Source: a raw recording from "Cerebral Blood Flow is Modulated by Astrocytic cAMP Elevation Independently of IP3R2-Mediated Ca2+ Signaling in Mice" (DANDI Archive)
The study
Astrocytes wrap the brain's blood vessels. The authors ask whether a rise in astrocyte cAMP changes vessel diameter, and whether that needs calcium release through IP3R2. In test mice, astrocytes express bPAC, a bacterial enzyme that makes cAMP under blue light.

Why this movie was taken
It is one of many recordings, not chosen for what it shows, and may be uneventful. It is from the comparison group for the bPAC mice: a male C57BL/6J mouse, 11 weeks, under ketamine-xylazine. Somatosensory cortex is seen from above with a one-photon macroscope (560 nm excitation). Astrocytes carry Pink Flamindo, which brightens as cAMP rises; vessels are dark and single cells are not resolved. Left: fluorescence, fixed contrast. Right: smoothed change from the first 18 s, black -12% to white +12%, mid-grey none. Blue light is on from 18.9 to 21.9 s; an even flash then is light leaking into the camera. Each of 150 frames averages four raw frames (0.8 s per frame, 0 to 119.2 s), an excerpt of a longer recording. Motion and bleaching are uncorrected; blood volume, movement and bleaching also change brightness. Scale not recorded; the view may be rotated or mirrored.

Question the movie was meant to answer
In a control mouse, does blue light alone change the fluorescence or the vessels, and if so when and where?

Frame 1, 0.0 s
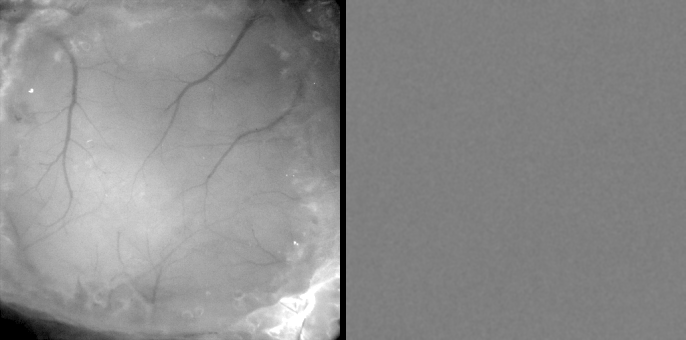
Beneath this cranial window, astrocytes of the somatosensory cortex wrap the blood vessels with their endfeet, placing them where they could influence vessel tone. Their Pink Flamindo glows more strongly as cytosolic cAMP rises, and here it gives a diffuse haze summed over many cells and depths, brightest in the central to lower cortex, which may reflect uneven expression or illumination as much as cAMP. Surface vessels cross it as dark, tapering branches because haemoglobin absorbs the light; arteries and veins cannot be told apart with confidence from shape alone.

Normally, transmitters such as noradrenaline raise astrocyte cAMP through receptors and adenylyl cyclases, while phosphodiesterases break it down. Vessel diameter depends on smooth muscle and pericytes, which respond to neurons, endothelium and astrocytes. In bPAC mice, blue light bypasses the receptors and makes cAMP directly. This comparison animal should lack that enzyme, so the pulse at 18.9 s tests what light alone does, through heating, sensor photochemistry or blood flow.

For now the cortex is at rest under ketamine-xylazine, which itself probably dampens noradrenergic drive. The change map is almost uniformly mid-grey, with only fine noise and no vessel-shaped pattern, so neither cAMP signal nor blood volume departs noticeably from baseline.

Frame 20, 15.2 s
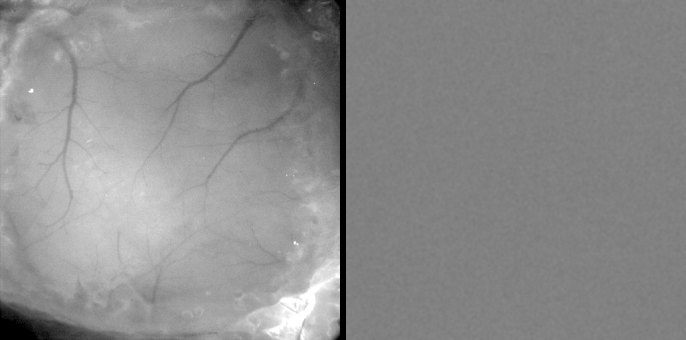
The cortex stays close to rest through these 15 s before the blue light: astrocyte cAMP, as reported by Pink Flamindo, neither climbs nor falls steadily, and the signal only wavers by about 0.2% either way. The change map remains mid-grey with no patch, so cAMP synthesis and breakdown are probably close to balance across the summed astrocyte population. Small opposing changes in single cells could still be hidden by this averaging.

The surface vessels keep the same course and width, but they are not perfectly steady. Averaged over several frames, the main vessels start about 0.1% darker than the tissue beside them and lose that trace by 5 to 10 s, too faint to see in one frame. Slightly less haemoglobin in the light path, slow vasomotion or instrument drift could each do this. It matters because it is a vessel trend that begins before any blue light.

Because the map is referenced to the first 18 s, these frames are part of their own baseline and should average near zero; what is informative is that no net drift of the whole field appears within them. Bleaching under the 560 nm light is therefore too small to see here, which gives a quiet background for judging the pulse at 18.9 s.

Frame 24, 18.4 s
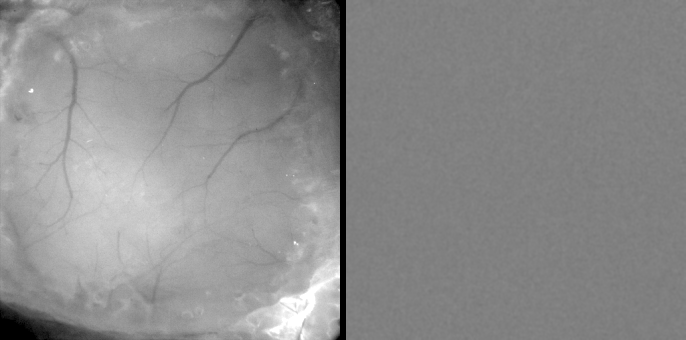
The cortex reaches the end of its dark baseline without a visible change: astrocyte Pink Flamindo fluorescence holds level from 15.2 to 18.4 s, and the surface vessels keep their course and apparent width. The change map shows only fine grain that reshuffles from frame to frame, with no patch that persists and no vessel outline, so neither a cAMP rise across the summed astrocytes nor a shift in blood volume is detectable.

This frame is the last before the blue light, and at 18.4 s it falls just outside the 18 s reference window, yet it still matches the baseline. The tissue therefore enters the pulse with no visible trend already under way. A lasting change after the light goes off would be easier to tie to the pulse, although spontaneous vasomotion or later bleaching could still coincide with it.

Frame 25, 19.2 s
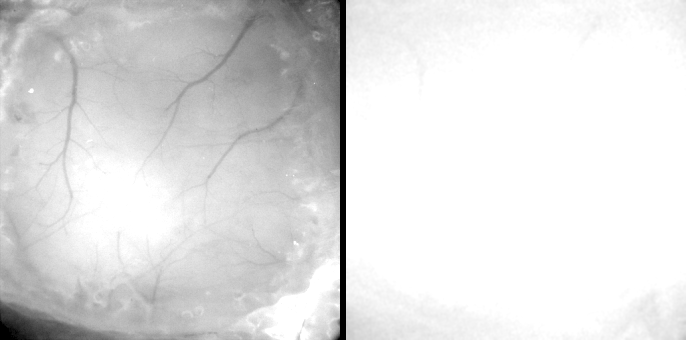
The cortex is now under the blue light, and nothing in this first lit frame shows that its astrocytes or vessels have responded. The whole field brightens within one 0.8 s frame, pushing the change map past its +12% limit across most of the cortex. That is what blue light leaking into the camera would do, perhaps with some blue-excited tissue fluorescence. Astrocyte cAMP would have to build up before Pink Flamindo brightened, and would be unlikely to jump almost everywhere at once, including over the window margins.

The rise is smaller toward the margins and along stretches of the upper vessels, probably because the beam is weaker at the edges and haemoglobin absorbs blue strongly; it need not mean dilation. The surface vessels keep their course and apparent width. With the map saturated, a modest cAMP or blood-volume change would be hidden, so the test of light alone must wait until the pulse ends at 21.9 s.

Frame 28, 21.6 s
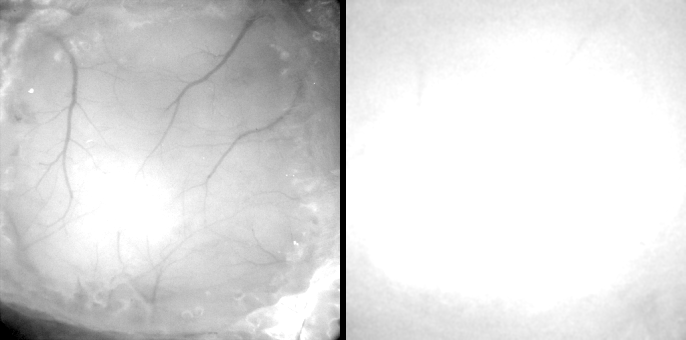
The cortex stays under the blue light for most of this interval, and two things seem to be added together. The bright window margin behaves as leaked light should: it is almost at full strength in the first lit frame, holds at 20.0 and 20.8 s, then falls by about a fifth at 21.6 s, when the lamp probably went off partway through the averaged frame. Over the cortex the glow is still building, from about 84% of its peak at 19.2 s to 97% at 20.0 s and its maximum at 20.8 s, and it falls less at 21.6 s. A partly lit first frame alone would scale both regions alike.

The extra part that accumulates over the cortex is at least 2 to 4% of resting brightness. Pink Flamindo is built on mApple (PMC5544736), and a related mApple sensor, R-GECO1, is brightened by blue light without any need for its ligand (PMC3586699), so a growing population of photoactivated sensor is the likeliest source. A rapid cAMP rise would need a cyclase this mouse should lack, but it cannot be excluded while the light is on.

The surface vessels keep their course and apparent width. Faint traces of the upper vessels in the change map match those at 19.2 s and fit haemoglobin absorbing blue light, not dilation. The map is clipped over most of the cortex, so modest blood-volume changes would be hidden.

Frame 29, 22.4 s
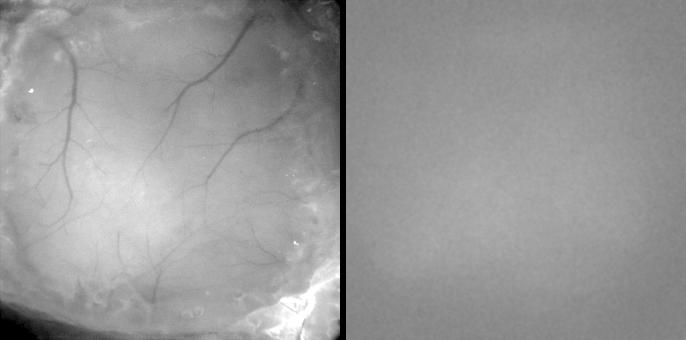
With the blue light off, the cortex loses most of the flash within one frame, so most of it was leaked light or fluorescence that stops with the lamp. An excess remains: the change map is about 3% above baseline over the central to lower cortex and about 1% along the margins.

This residue is not simply a weaker copy of the flash. It keeps about 14 to 16% of the flash's strength over cortex but only about 4% over the bright window margin, which a fraction of leaked light would not do. It therefore comes mainly from the sensor-bearing cortex. Pink Flamindo is built on mApple (PMC5544736), and mApple-based sensors such as R-GECO1 and RdLight1 stay bright for hundreds of milliseconds after blue light whether or not they have bound their ligand (PMC3586699, PMC11095934), so photoactivated sensor is the likeliest source. In cultured cells blue light itself raised Pink Flamindo little (PMC5544736), and a small, real astrocyte cAMP rise or another lingering tissue emission cannot be excluded from one frame; how quickly it fades will help separate them.

The surface vessels keep their course and apparent width, and none stands out in the change map, so there is no visible dilation or constriction yet.

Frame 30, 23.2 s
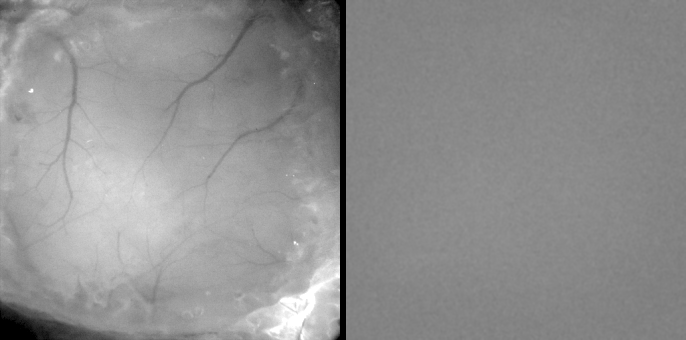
The cortex loses about two thirds of its residual brightening within one 0.8 s frame, so the excess at 22.4 s was not a lasting rise in astrocyte cAMP. The change map drops from about 3% to about 1% above baseline over the central cortex, and the remainder, though faint, keeps the same broad shape, strongest centrally and fading toward the margins.

So fast a loss is not how cAMP is expected to leave astrocytes. In mouse cortex, astrocyte cAMP raised by noradrenergic fibres takes tens of seconds to peak and lasts longer still (PMC6981284). A diffuse fall in blood volume would also be unlikely to reverse this quickly. The pace is close to that of R-GECO1, an mApple sensor whose blue-activated state decays with a half-life of about 0.6 to 0.9 s (PMC3586699). Leaked light cannot account for it, since the excess is still fading in a second fully dark frame and stays concentrated over cortex.

The surface vessels keep their course and apparent width, and none appears in the map. Vascular responses often take a second or more to develop, so a delayed change remains possible.

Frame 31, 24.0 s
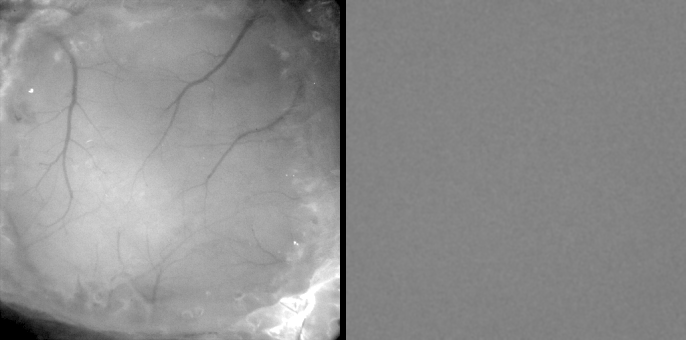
The cortex is nearly back at its pre-light level about two seconds after the pulse, but the tail of the brightening has not quite gone. The change map is about 0.4% above baseline over the central cortex and 0.2% toward the margins, and this small difference between centre and margin still exceeds the baseline noise, although a single frame looks almost even.

The excess has shrunk to about a third with each 0.8 s frame since 22.4 s, a simple exponential with a time constant near 0.7 s. That regular decay in the dark fits photoactivated Pink Flamindo returning to its resting state, and it does not fit leaked light, which should stop with the lamp, or clearance of astrocyte cAMP, which should be slower. The movie cannot prove the mechanism, because no cAMP-insensitive version of the sensor was imaged.

The surface vessels keep their course and apparent width and leave no clear outline in the map, so neither early dilation nor constriction is visible. Slower effects, such as a gradual cAMP rise or a delayed blood-volume change, remain open.

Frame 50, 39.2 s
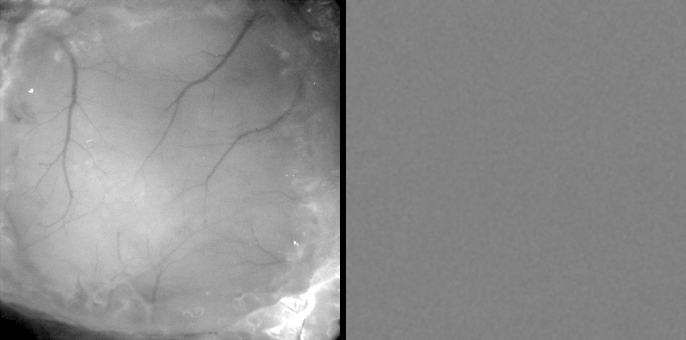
The cortex stays at its pre-light level to about 17 s after the pulse, so blue light alone has set off no delayed astrocyte response that this recording can resolve. The last of the post-light tail is gone by about 26 s, and Pink Flamindo then neither climbs nor sags: it wavers between 0 and about 0.3% above baseline, with no patch that persists. The absence of a downward trend also suggests that the pulse caused little lasting bleaching.

The vessels give no sign of photodilation. In mice without opsins under this same anaesthetic, blue light relaxes arteriolar smooth muscle and widened arterioles by roughly a quarter, leaving veins unchanged (PMC5290324). Here the three largest surface vessels keep their width to within about 1%, so a dilation of that size is excluded in them, though they may be veins and finer arterioles are not measured. In frames averaged together these vessels are about 0.1% lighter than the tissue beside them. That is the direction of slightly less, not more, haemoglobin. It extends a lightening already under way in the first seconds of the recording, so it cannot be credited to the pulse, and calibre does not change with it.

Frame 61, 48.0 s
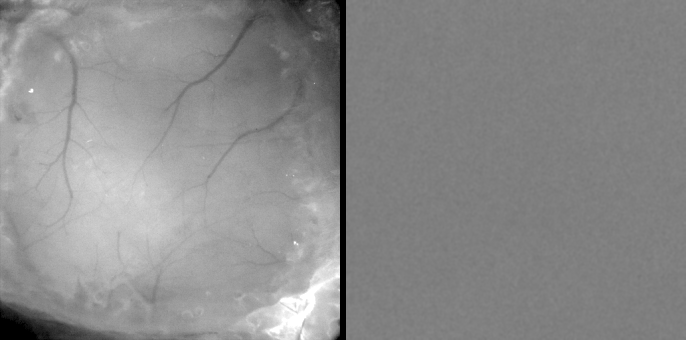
The cortex remains at its pre-light level to about 26 s after the pulse, with no visible change in its astrocytes. Pink Flamindo fluorescence slips by about 0.2% from 39.2 s, slightly more in the centre and lower cortex on the side of the long, single vessel than at the opposite edge. That shift is no larger than the earlier wavering, so it cannot be assigned to falling cAMP, rising blood volume or bleaching.

The surface vessels keep their course and width, and the very faint light outline along the main ones, about 0.1% and seen only in averaged frames, neither grows nor fades. It behaves as a steady offset from the baseline and not as a response unfolding after the light.

This longer quiet stretch makes a slow, light-triggered rise in astrocyte cAMP less likely. Without bPAC, the light would have to act indirectly, for example by prompting noradrenaline release that engages the astrocytes' own cyclases. In mouse cortex, driving noradrenergic fibres for 3 to 5 s did not measurably raise astrocyte Pink Flamindo; 10 s or more was needed (PMC6981284). Any warming from a 3 s pulse should also have largely dissipated into tissue and blood, leaving little to drive a late vascular change.

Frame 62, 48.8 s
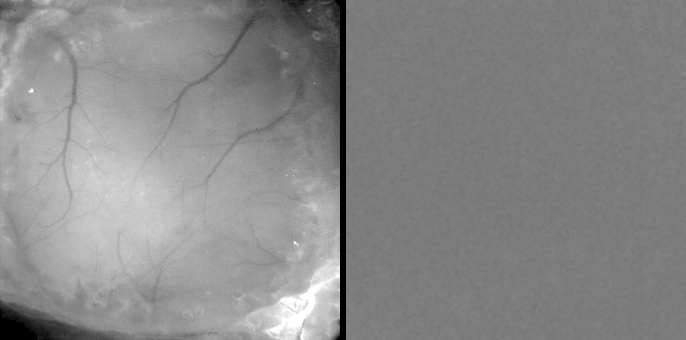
The cortex shows no resolvable response in this 0.8 s step, about 27 s after the pulse. The change map darkens by about 0.3%, one of the largest single steps outside the pulse, and leaves the field slightly below its pre-light level for the first time since the light.

The dimming is nearly even, as deep at the window margins, including the bright one, as over the cortex. Astrocytes losing cAMP would probably not dim so uniformly within one frame, and a rise in blood volume should be strongest where vessels are dense. A small drop in excitation light or camera level is the simplest reading; a similar upward step occurred near 34 s. Bleaching would have to appear as a lasting decline over many frames. The surface vessels keep their course and apparent width, with no clear outline in this single map, so there is still no sign of late dilation or constriction.

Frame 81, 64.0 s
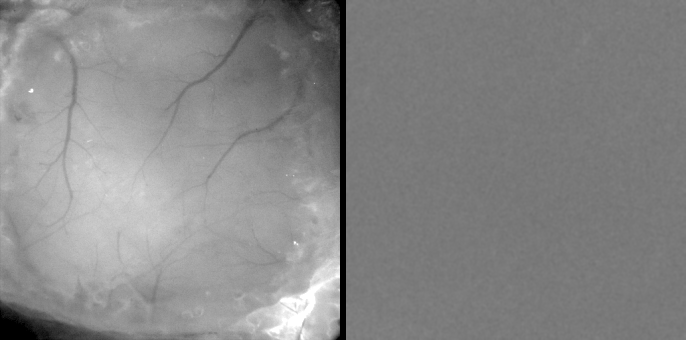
The cortex shows no distinct late response up to about 42 s after the pulse, but its Pink Flamindo signal is now sinking slowly. From about 0.4% below the pre-light level at 48.8 s the central cortex drifts to 0.6% below by about 55 s and 0.8% below at 61.6 s, recovering only to 0.65% by 64.0 s. The signal never returns to baseline in this interval, so this is a shallow decline with wavering on top of it and not a dip that reverses. Gradual bleaching of the sensor under 560 nm light or lamp drift is the simplest guess; a small fall in resting astrocyte cAMP or a diffuse rise in blood volume would look much the same.

The surface vessels keep their course and width. A faint lighter streak catches the eye along the large upper vessel at 56.0 and 64.0 s. Averaged over the interval, a similar outline of about 0.1% runs along all the main vessels, so those frames are mostly noise peaks on a steady trace. Less haemoglobin in the vessels could give it, but calibre is unchanged, and since the outline has not grown as the field dims it does not show a new constriction.

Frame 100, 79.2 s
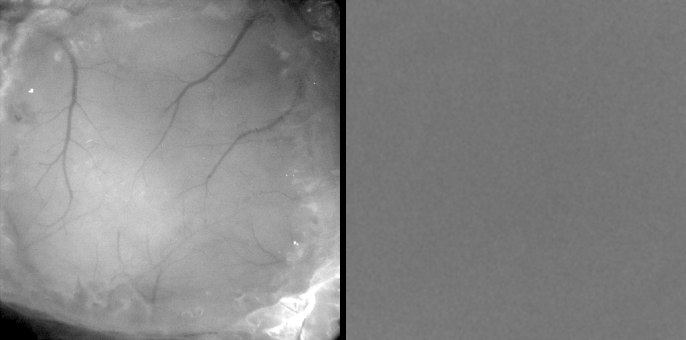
The cortex still shows no resolvable late response about 57 s after the pulse, but Pink Flamindo fluorescence goes on sagging very slowly. Over the central cortex the signal falls from about 0.65% below the pre-light level at 64.0 s to about 1% below. Most of this step is present by about 70 s, and the later frames waver around the lower level without returning.

The dimming is broad and shallow, a little deeper over the central cortex than at the margins, and forms no discrete patch. Gradual bleaching of the sensor under continuous 560 nm light is the simplest guess; a slight fall in astrocyte cAMP, a diffuse rise in blood volume or lamp drift would look much the same. Nothing in its slow course is timed to the blue light.

The surface vessels keep their course and width. In averaged frames the main vessels remain about 0.1% lighter than their surroundings, no more than before. A steady trace while the tissue dims gives no support for vessels progressively filling with blood or narrowing.

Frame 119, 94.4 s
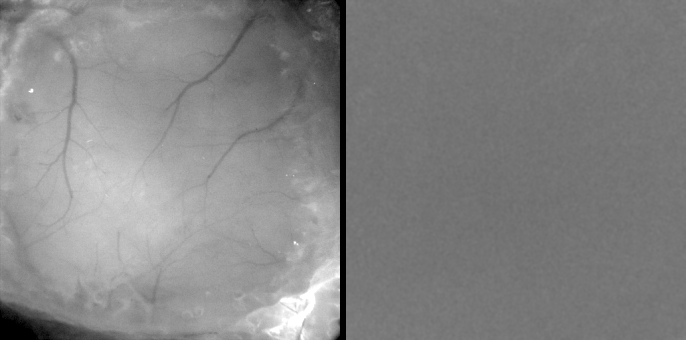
The cortex shows no new response up to about 72 s after the pulse; its Pink Flamindo signal stays near the slightly lowered level reached by 79.2 s, about 1% below the pre-light level. It partly recovers around 86 and 89 s and dips again by 91 to 94 s, so any further decline is no larger than the wavering. Bleaching remains possible, but a steady loss is not clearly visible within this stretch. Slow fluctuations in blood volume or lamp output could explain the plateau and wavering equally well, and a small fall in resting astrocyte cAMP cannot be separated from them.

The surface vessels keep their course and width. The faint lighter streak along the large upper vessel stands out at 94.4 s, but in averaged frames the same outline is present throughout and on the other main vessels too, at about 0.1%. It is therefore a steady offset that one frame happens to show well. Sideways movement is a poor explanation, because the tissue shifts by only a few hundredths of a pixel and the trace is lighter along the vessel itself. A slight, lasting loss of vessel darkness without a change in calibre fits better, and it has no link in time to the light.

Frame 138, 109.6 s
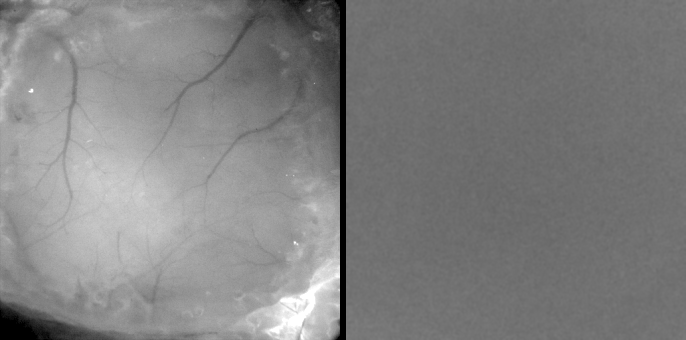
The cortex still shows no distinct response up to about 88 s after the pulse, but its Pink Flamindo signal now sags a little further. It holds at about 1.1% below the pre-light level over the central cortex until 97 s, drops by about a quarter of a percent at 98.4 s, and reaches about 1.6% below by 102 s. It then stays low, ending about 1.75% below there and 1.5% below across the whole field. Staying below the 79 to 94 s plateau confirms a slow decline, although it comes in steps about the size of the wavering.

The 98.4 s step is broad and nearly even, like a small lamp or camera shift, whereas the accumulated dimming is slightly deeper over the central cortex than near the margins. Sensor bleaching would probably look like this if 560 nm excitation is strongest there, but a diffuse rise in blood volume or a small fall in resting astrocyte cAMP would also fit. Its late, gradual course gives little reason to blame the pulse.

The surface vessels keep their course and width. The streak along the large upper vessel is hard to see in single frames, but averaging still shows the main vessels about 0.1% lighter than their surroundings, unchanged from before.

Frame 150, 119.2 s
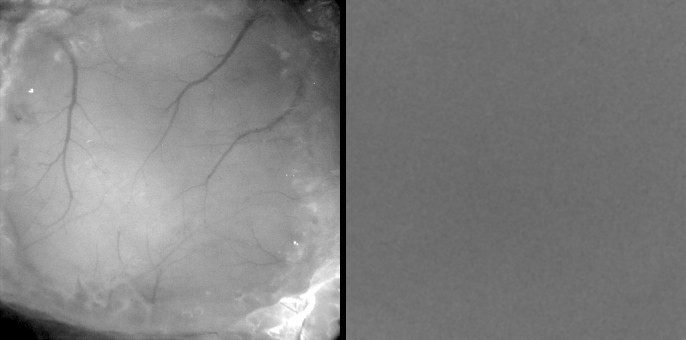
The cortex ends the recording about 97 s after the pulse without a distinct response. Pink Flamindo stays at the lowered level reached by 109.6 s, about 1.5% below the pre-light level across the field and 1.6 to 1.8% over the central cortex, and wavers without falling much further. The dimming is still broad and a little deeper centrally, so bleaching, a diffuse rise in blood volume and a small fall in astrocyte cAMP remain inseparable.

The surface vessels keep their course and width, and the main ones stay about 0.1% lighter than their surroundings in averaged frames. A tiny dark mark beside the large upper vessel is clearest at 119.2 s but was faintly present in the frames before it. It is confined to one spot and does not run along the vessel, so it is unlikely to be dilation.

In this mouse, then, blue light gave an immediate field-wide flash, probably mostly leaked light, plus a brightening over the cortex that built during the pulse and decayed with a time constant near 0.7 s. That tail fits photoactivation of the mApple-based sensor. No sustained cAMP rise or vessel change followed that this view can resolve, as expected without bPAC, though one animal cannot exclude small or deep effects.

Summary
Cortical astrocytes wrap the vessels with endfeet. Their cAMP reflects synthesis by receptor-driven cyclases and breakdown by phosphodiesterases, and Pink Flamindo reports it here as a haze summed over many cells. Vessel calibre is set by smooth muscle and pericytes, which receive signals from neurons, endothelium and astrocytes. This comparison mouse should lack bPAC, so blue light has no direct route to cAMP.

From 0 to 18.4 s the cortex was quiet, wavering by about 0.2%. From 19.2 to 21.6 s the whole field brightened, probably mostly by leaked light, but over the cortex the glow kept building until 20.8 s while the bright window margin was near full strength at once. After the light, about 3% excess at 22.4 s fell to 1% at 23.2 s and 0.4% at 24.0 s over the central cortex. The signal then held within about 0.3% of baseline until 48 s, stepped down at 48.8 s and sagged slowly to about 1.5% below (1.6 to 1.8% centrally) at the end. The largest surface vessels kept their course, and their width to within about 1%.

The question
Blue light changed the recorded brightness at once, across the field, and left a tail over the cortex lasting about two to three seconds, but set off no lasting change in astrocyte fluorescence or surface vessels that this view resolves. The movie answers partly. The frames from 26 to 48 s, matching 0 to 18.4 s within about 0.4%, are the clearest evidence against a sustained response. The map is clipped over most of the cortex from 19.2 to 21.6 s, so a modest response during the light would be hidden. The sag begins about 27 s after the pulse. Four other control recordings sag by about 1 to 3% over the same period, and this mouse sags more after a 1 s pulse than after this 3 s one, so it does not scale with the blue light; there is still no unlit recording. Blue light dilates arterioles, not veins, in naive mice under ketamine-xylazine (PMC5290324), and the vessels measured here may be veins. Finer and deeper vessels remain untested.

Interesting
The excess after the pulse decays in the dark with a time constant near 0.7 s, and it is several times stronger relative to the flash over cortex than over the bright margin. A second control mouse given 3 s of light shows the same decay. Leaked light cannot do this. Photoactivation of the mApple-based sensor fits well, since R-GECO1 decays with a half-life of 0.6 to 0.9 s after blue light (PMC3586699), and it would mimic fast cAMP in bPAC mice. I am confident of the tail and moderately confident of its cause. Pulsing a cAMP-insensitive sensor mutant and sensor-free tissue would test it.

The slow sag after 48 s is slightly deeper over the central cortex. It could be bleaching, rising blood volume or falling resting cAMP, and some of its steps are so even that lamp or camera drift must contribute. I am sure of the decline, but not of its cause. Unlit recordings at several 560 nm powers, with haemoglobin reflectance imaging, would separate these.

In averaged frames the main vessels lighten by about 0.2% relative to their surroundings between the first seconds and about 30 s, then stay so. Part of this precedes the light and width does not change, so it is not a response to the pulse that I can identify. Slightly less haemoglobin in the vessels or optical drift could explain it. Diameter and reflectance measurements at higher magnification would decide.

